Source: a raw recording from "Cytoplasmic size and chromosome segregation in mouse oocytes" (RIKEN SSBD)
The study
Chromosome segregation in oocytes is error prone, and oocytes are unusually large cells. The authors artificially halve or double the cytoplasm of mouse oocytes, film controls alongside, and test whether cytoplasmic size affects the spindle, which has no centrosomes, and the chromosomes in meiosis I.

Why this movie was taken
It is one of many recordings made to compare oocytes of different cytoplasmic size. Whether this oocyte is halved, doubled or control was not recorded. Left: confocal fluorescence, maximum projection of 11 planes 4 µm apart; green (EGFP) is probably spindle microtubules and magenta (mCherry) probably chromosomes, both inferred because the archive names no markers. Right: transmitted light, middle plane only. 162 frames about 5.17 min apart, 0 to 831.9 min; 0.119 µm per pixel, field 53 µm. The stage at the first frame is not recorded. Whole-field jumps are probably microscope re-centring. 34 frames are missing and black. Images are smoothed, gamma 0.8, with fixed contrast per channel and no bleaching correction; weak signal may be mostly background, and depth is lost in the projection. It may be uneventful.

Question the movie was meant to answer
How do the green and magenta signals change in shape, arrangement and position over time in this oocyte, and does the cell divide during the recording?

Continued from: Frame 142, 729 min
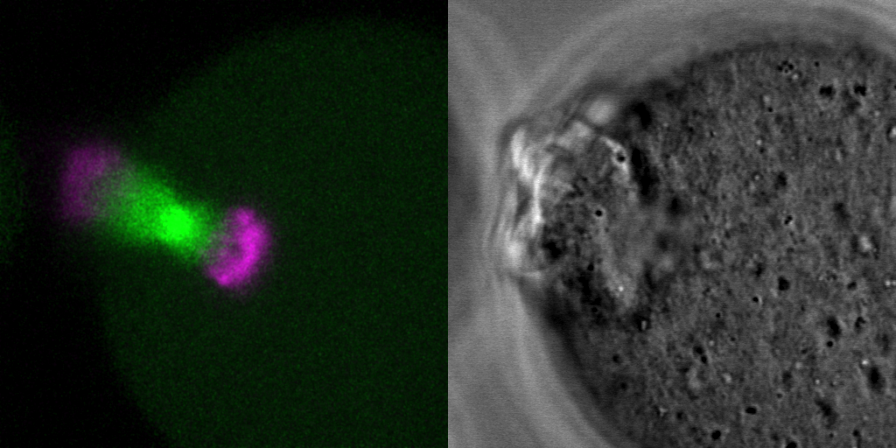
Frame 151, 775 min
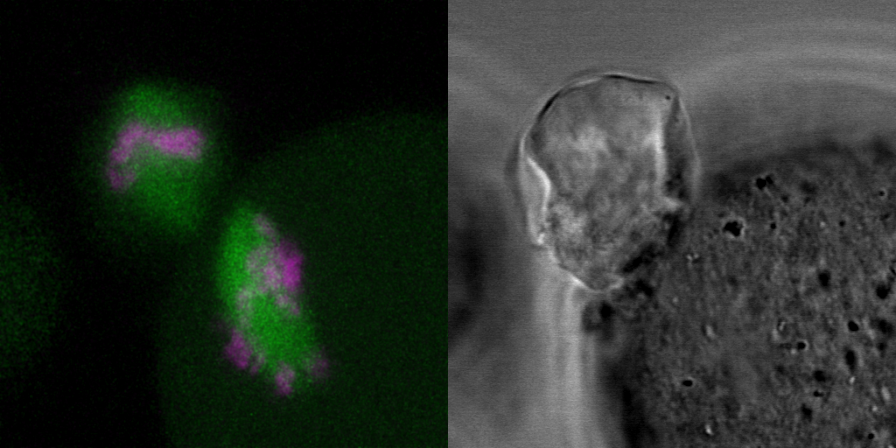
The oocyte has divided unequally and is already building new microtubule arrays in both products, answering the earlier question about division. Between 729 and 760 min the homologue sets stay about 19–22 µm apart while the microtubule focus narrows from about 4–5 to 2.5 µm, forming an hourglass. This is probably the actomyosin ring compressing the bundles into a midbody. At 770 min a microtubule thread about 1 µm wide still joins the polar body to the oocyte's new array; by 775 min it is no longer visible. The last microtubule link was therefore probably lost then, though a dim or out-of-range thread could persist, and loss of microtubules does not prove that the membrane bridge was cut. The rounded polar body, about 20 by 26 µm, now has its own outline.

From 744 to 760 min the inner chromosomes loosen into a broad, hollow group as microtubules refill the zone beside them. By 775 min they lie along an array about 22–24 µm long, unaligned and still condensed. No nucleus is visible, consistent with direct entry into meiosis II, when CDK1 activity is known to rise again. The polar body's chromosomes form a bent bar with microtubule signal on both sides, suggesting spindle-like assembly there too.

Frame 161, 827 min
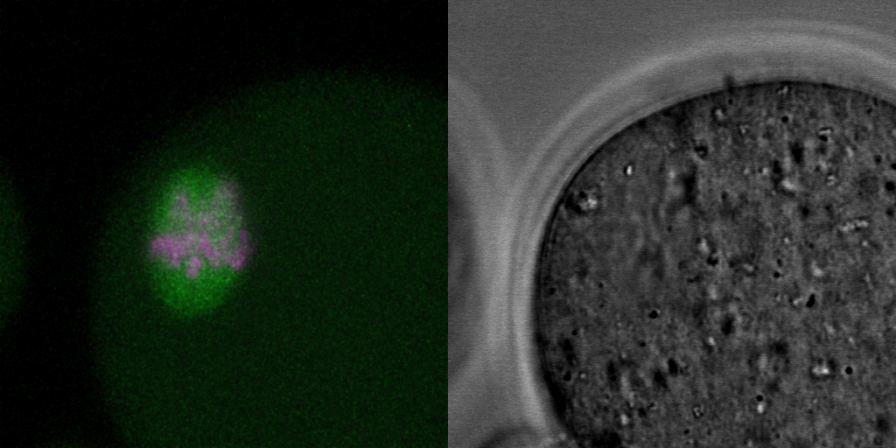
The oocyte is organizing its meiosis II spindle, having gone from division to a new bipolar-looking array without visibly re-forming a nucleus. Most of the change comes between 775 and 785 min: the microtubule array shortens from about 24 to 19 µm, and scattered chromosomes gather in a band across a compact barrel, although tilt may exaggerate this. Kinetochore attachments and kinesins probably recentre the chromosomes, each now a sister pair held by centromeric cohesin. The chromosomes still span about 9–12 µm along the axis, so this is prometaphase II, not an aligned plate. The spindle stays near the cortex, its centre about 11–12 µm away and its axis roughly parallel to it, as is usual before sperm activation.

The polar body shifts around the oocyte, squeezing beside its neighbour, and leaves view while the spindle does not follow. This favours a cut or very flexible connection, though oocyte rolling may contribute. Its chromosomes disperse into clumps as its microtubule signal fades, which weakens the earlier suggestion of spindle assembly there, although depth could also dim it.

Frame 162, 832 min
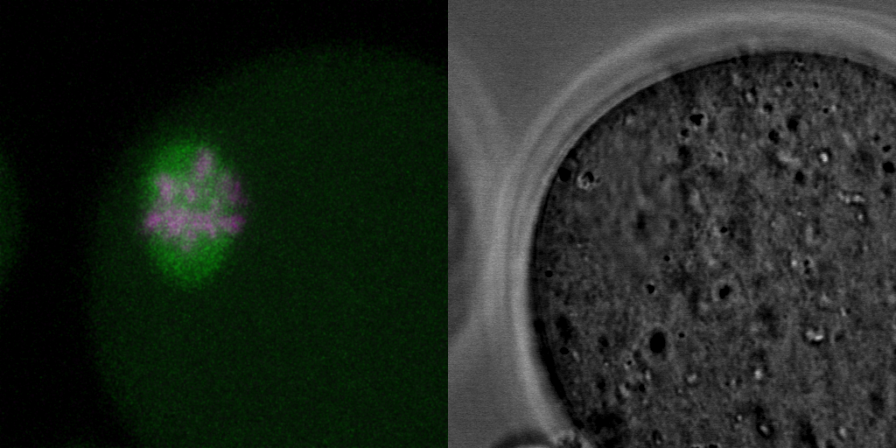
The oocyte ends the recording in prometaphase II, with its new spindle stable in size but its chromosomes still not fully aligned. The barrel remains about 19 µm long and 11–12 µm wide. Many chromosomes form a band across it near the middle, while several separate bodies lie in one half, so the total span along the axis is still about 12 µm. Probably most sister pairs have attached to both poles and the others are still congressing. The band looks slightly straighter than at 827 min, but tilt could do this in one interval.

The spindle keeps its distance from the cortex while cell edge and spindle shift together by about 3 µm. The zona appears to move less, so the oocyte has probably slipped or rolled within it, which would also bring different granules into focus.

The movie therefore shows one unequal division, followed by re-entry into meiosis II without a visible nucleus. Metaphase II arrest, normally maintained by Emi2 in mouse eggs, is not yet demonstrated.

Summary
A mouse oocyte segregates chromosomes with a spindle built around them without centrosomes, then divides very unequally to keep its cytoplasm. This oocyte lost its nucleolus between 5 and 16 min, marking germinal vesicle breakdown. Microtubules surrounded the chromatin by 31 min, formed a ball that spread the chromosomes outward, and elongated into a barrel about 26–27 µm long by 103 min. Bivalents gathered, spread again at 134 min, then stretched along the axis and formed a plate by 264 min. One body strayed close to a pole at 269–274 min, probably a bivalent still correcting its attachments; no body lay near a pole once the spindle was side-on again by 579 min. The oocyte stayed near metaphase I for more than six hours while its spindle changed orientation and came to lie nearer the cortex.

Anaphase I became visible between 661 and 667 min, probably when the APC/C released separase, after the spindle had turned from parallel toward pointing at the cortex. The homologue sets moved about 19–22 µm apart, the central microtubules narrowed to a focus, a thin microtubule thread remained at 770 min, and none was visible at 775 min. Without visibly re-forming a nucleus, the oocyte built a barrel about 18–19 µm long and ended in prometaphase II, its chromosomes not fully aligned.

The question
The movie answers the division part clearly: the oocyte divided once, extruding a polar body. Homologue separation at 667–687 min, the narrowing central spindle at 703–760 min and the separate polar body at 775 min show this, although a thin membrane bridge could persist.

The arrangement changes are also clear in outline: chromatin around the nucleolus (0 min), chromosomes belted around a barrel (212 min), a plate seen down its axis (429 min), two separated sets (703 min), and a new spindle (832 min). Position is answered in part: the chromosomes' distance from the nearest visible cortex fell from about 22 µm at the start to 16–17 µm at 83–274 min, 14 µm by 310 min and 11–12 µm from about 430 to 620 min. Rolling, a change of cell outline and depth prevent a full account of how much of this was migration. Chromosome counts, segregation accuracy and the effect of cytoplasmic size remain unanswered; the fitted diameter of 55–59 µm is compatible with halving, but the size class is unknown. Anaphase came about 11 hours after breakdown here, and at roughly 7, 7 and 14 hours in three other oocytes of the dataset, so one oocyte's timing says little about size.

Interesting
First, the spindle lay parallel to the nearest cortex at 579–620 min, 11–12 µm from it, and turned to about 35° from the direction toward the cortex by 661 min, before visible separation. The array then moved from about 14 to 8 µm from the outline as the cortex protruded. The turn is clear in projection; that it was active rotation is probable, since rolling should not change the spindle's angle to its own cortex. The later push fits actin-driven movement after anaphase onset [PMC6168559]. Three-dimensional tracking with an actin marker and formin inhibition in halved and doubled oocytes would test both steps.

Second, a ring of bivalents surrounded a central cluster at 310–429 min. In other mouse oocytes, inner bivalents stretch earlier, and when kinesin-5 is reduced the outer ones favour wrong attachments [PMC12457643]. Whether the outer bivalents here were at greater risk, or whether the straying body came from the rim, is a guess. Kinetochore tracking and cold-stable microtubule staining could tell.

Third, the oocyte's chromosomes gathered beside microtubules while the polar body's dispersed after 775 min as its microtubule signal faded. Small volume alone is a weak explanation, because in another oocyte of this dataset a polar body about 22 µm wide kept microtubules around its chromosomes for more than six hours. Depth or differences in CDK1 activity remain possible. Confidence is moderate for the dispersal and low for the cause; deeper imaging with a CDK1 sensor would test it.

